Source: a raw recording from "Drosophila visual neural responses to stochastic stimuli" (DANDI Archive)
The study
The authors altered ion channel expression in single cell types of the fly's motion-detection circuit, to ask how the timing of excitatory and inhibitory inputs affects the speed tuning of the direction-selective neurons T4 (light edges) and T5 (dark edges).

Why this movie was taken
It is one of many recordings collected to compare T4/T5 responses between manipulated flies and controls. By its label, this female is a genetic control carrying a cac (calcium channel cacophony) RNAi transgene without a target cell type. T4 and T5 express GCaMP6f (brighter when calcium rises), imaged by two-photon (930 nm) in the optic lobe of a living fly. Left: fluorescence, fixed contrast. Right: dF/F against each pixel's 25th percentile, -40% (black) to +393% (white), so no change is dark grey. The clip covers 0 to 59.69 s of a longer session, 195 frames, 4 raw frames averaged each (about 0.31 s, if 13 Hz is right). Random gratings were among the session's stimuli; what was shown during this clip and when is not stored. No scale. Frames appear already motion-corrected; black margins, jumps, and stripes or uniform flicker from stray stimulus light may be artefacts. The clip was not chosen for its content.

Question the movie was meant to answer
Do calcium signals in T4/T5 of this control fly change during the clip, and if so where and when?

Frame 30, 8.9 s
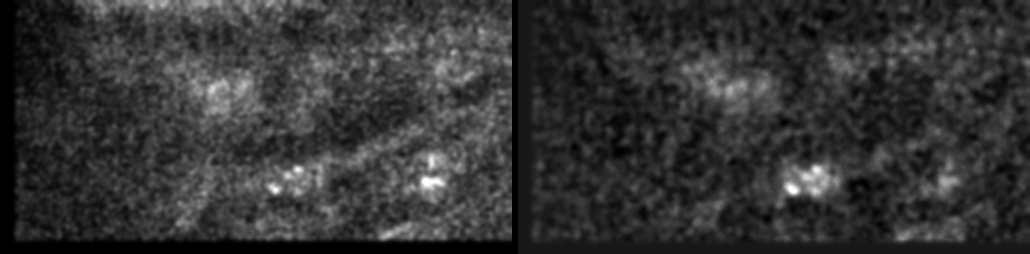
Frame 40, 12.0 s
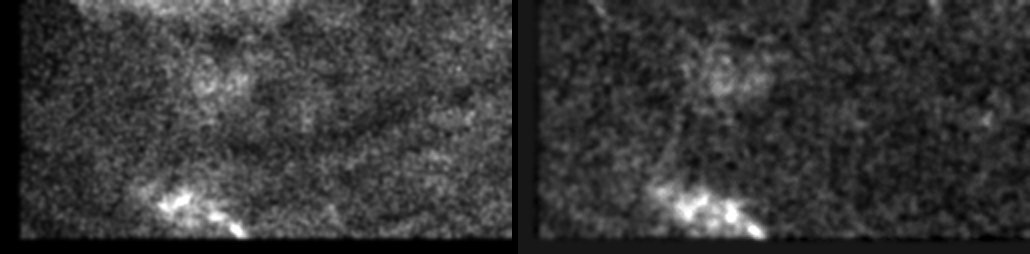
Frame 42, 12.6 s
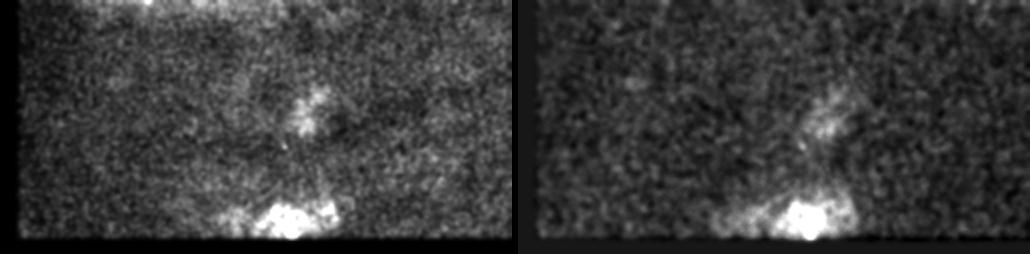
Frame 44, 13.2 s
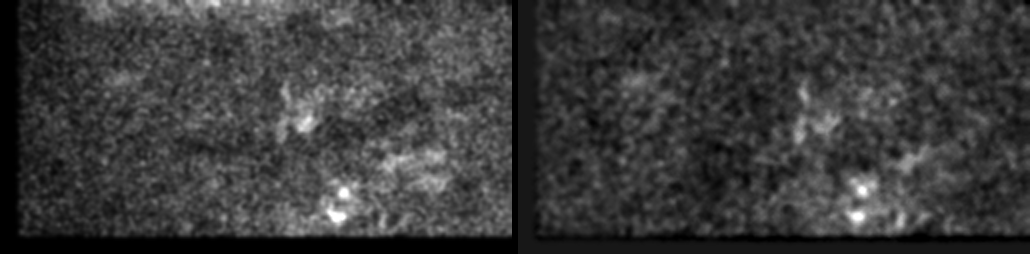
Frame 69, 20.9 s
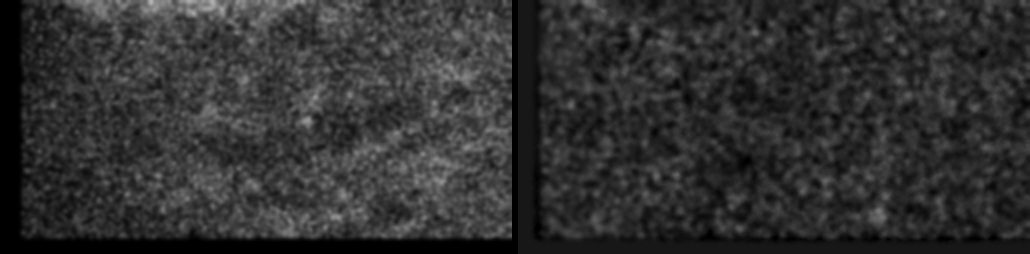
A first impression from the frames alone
Groups toward the end of the path respond 2 to 3 s before the sweep enters, in the bouts that run toward the oblique band. Seen in frames: middle and far-side sites are active from 8.6 to 10.8 s before the front appears opposite at 11.1 s. Weak far-side activity from 21.5 s precedes the front of 23.7 s, and 56.6 to 58.8 s precedes the group at 59.7 s. In the fifth bout this early activity moves from the outer band to its inner end, against the direction of the sweep expected to follow. The third and fourth bouts show no such lag: band activity leads straight into the sweep. A single edge crossing one retinotopic map should not light the end of the path first. Inference: another layer or preferred direction, a second stimulus feature elsewhere on the screen, or a response to edge appearance.

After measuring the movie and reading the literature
Early motion-cell activity starts as the screen brightens
In one fly, some groups of motion-detecting nerve endings light up about 2.5 seconds before a wave of activity crosses the tissue, but they start as stray light shows the screen already brightening, so they are probably an earlier effect of the same light stimulus.

What cannot be tested comes first: there is no stimulus record, receptive-field map or motionless light step, so the cause of the early activity is inferred.

T4 and T5 terminals lie in stacked layers of the lobula plate, each tuned around one motion direction. The first reader saw groups active 2 to 3 s before a sweep crosses the field and asked how the end of the path could light first.

The early activity is real. In bout 1 an upper blob, a cluster at the inner end of the oblique band and a pair of spots rise at 8.6 s to z 46, 31 and 14, while the sweep's start group is silent until 11.1 s. It holds on frames not used to choose the pixels (10.7 against 0.3). Only bout 1 shows the full sequence: bout 5 repeats the early phase with just the sweep's first frame, and in bout 2 a weaker lead is confined to the pair and far right.

In this fly the paradox weakens. Kymographs put the sweep of bouts 1-2 on the lowest arc, and the early cluster and blob on two arcs above; the second arc sweeps the other way in bouts 3-4, and in bout 5 its early activity drifts that way. The pair and far-right sites do lie on the sweep's end. Pixel overlap is mixed: bout 4 does not support the second-arc placement, and the five other flies show no common layer pattern. So I make no general claim about opposite layers.

Stray stimulus light serves as a photometer, since the full offset is nearly independent of tissue brightness. In this fly it rises in two steps, at 8.6 and 11.7 s, flat in between; the early sites begin on the first and the sweep at the second. Background brightening precedes or coincides with early activity in 4 of 6 flies; in two it is detected later, one being very noisy.

All five other flies, including the CT1 knockdown, show early activity at the same clock time. It recurs in bout 5 above quiet-window levels in four of five, but a lead of 2 s or more over the sweep is found in three.

I favour an earlier part of the same light epoch acting on other receptive-field positions or layers (60%). A flash response alone (25%) fits the onset but less well the 2.5 s duration and drift. Averaging cannot create the lag; a single plane may hide parts of the sweep.

The source paper was unreadable. The nearest paper opened, PMC13211874, already reports small T4 flash responses. What is left is a description, not a mechanism.

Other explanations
Full-field flash or edge-appearance response of T4 as the sole cause: about 25%. For: starts with the first brightening, much of band C lights together at 8.9-9.5 s, silent at the dark bout in 4 of 6 flies. Against: about 2.5 s on a flat light level, peak at 9.5-10.5 s, few sites, drift along B. Test not possible: light step without motion.
Independent second stimulus feature: about 8%. Would fit all data; needs the stimulus file.
Network or anticipatory activity before the edge on one map: about 4%. Against: it begins with brightening in 4 of 6 flies.
Motion, focus, projection or stray-light artefact: about 2%. Uniform stray light cannot light some sites and not others; motion fails because the start group is unchanged while the blob rises.
Spontaneous activity: about 1%; same clock time in 6 of 6 flies.

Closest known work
Nearest: PMC13211874 (opened). Same: T4/T5 GCaMP6f terminals by lobula plate layer, ON/OFF edge screen, and a small control T4 response to full-field ON flashes. Differs: separate flash stimulus; the passages read do not describe an early phase before a sweep.
PMC8769539 (opened): layers A-D with topographic maps of direction tuning, so one stimulus can drive different layers and places. Differs: stimulus position known; no such timing in passages read.
PMC5047565 (opened in part): motion directions activate distinct sublayers; gratings, no two-phase timing.
PMC6823504 (opened in part): only mentions stimuli on a panoramic screen.
PMC8371135 (opened in part): flash responses of T5 inputs, not T4/T5.
Left as new: only the description of an early phase in these recordings; no new mechanism.

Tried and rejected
Measurements against my reading: (a) Overlap of early top-2% pixels with the top 10% of each sweep, chance 0.10. Main: bout 1 sweep 0.55, bout 2 0.00, bout 3 0.85, bout 4 0.02. The 0.55 includes the early sites' own tail from 11.1 s (blob still z 35.6) and the 0.85 the blob's own bout-3 activity, so neither proves a layer; the 0.02 in bout 4 does not support arc B. Others: other2 0.68/0.00/0.02/0.52, other3 all 0.00-0.01, other4 0.03/0.36/0.32/0.62, other5 0.32/0.64/0.00/0.00, other6 0.41/0.18/0.02/0.00. At the stricter top 2%, overlap with sweep 1 is 0.09, 0.00, 0.00, 0.03, 0.00, 0.31. A general 'opposite layer' claim is therefore dropped. (b) Background rises after early activity in others 5-6; p10 gave 8.0 and 6.8 s instead, so it is unreliable there. (c) During step 1 the brightness rise correlates with resting brightness (r 0.45), so tissue response contaminates it. (d) Bouts 1 and 3 are not one path reversed: step gaps 3.1 and 1.8 s. (e) Sweep-speed fits on arcs with little sweep were discarded.
Data handling: averaging 4 raw frames blurs times by 0.31 s and cannot make a 2.5 s lag. The 25th-percentile dF/F was not used for z; I used the fluorescence panel with quiet-frame baselines. A single optical plane could hide out-of-plane parts of a sweep, so 'start' and 'end' of path apply only to this plane. The 60 s excerpt cuts off bout 5's sweep. Shifted frames were excluded across flies; the raw file was not available.

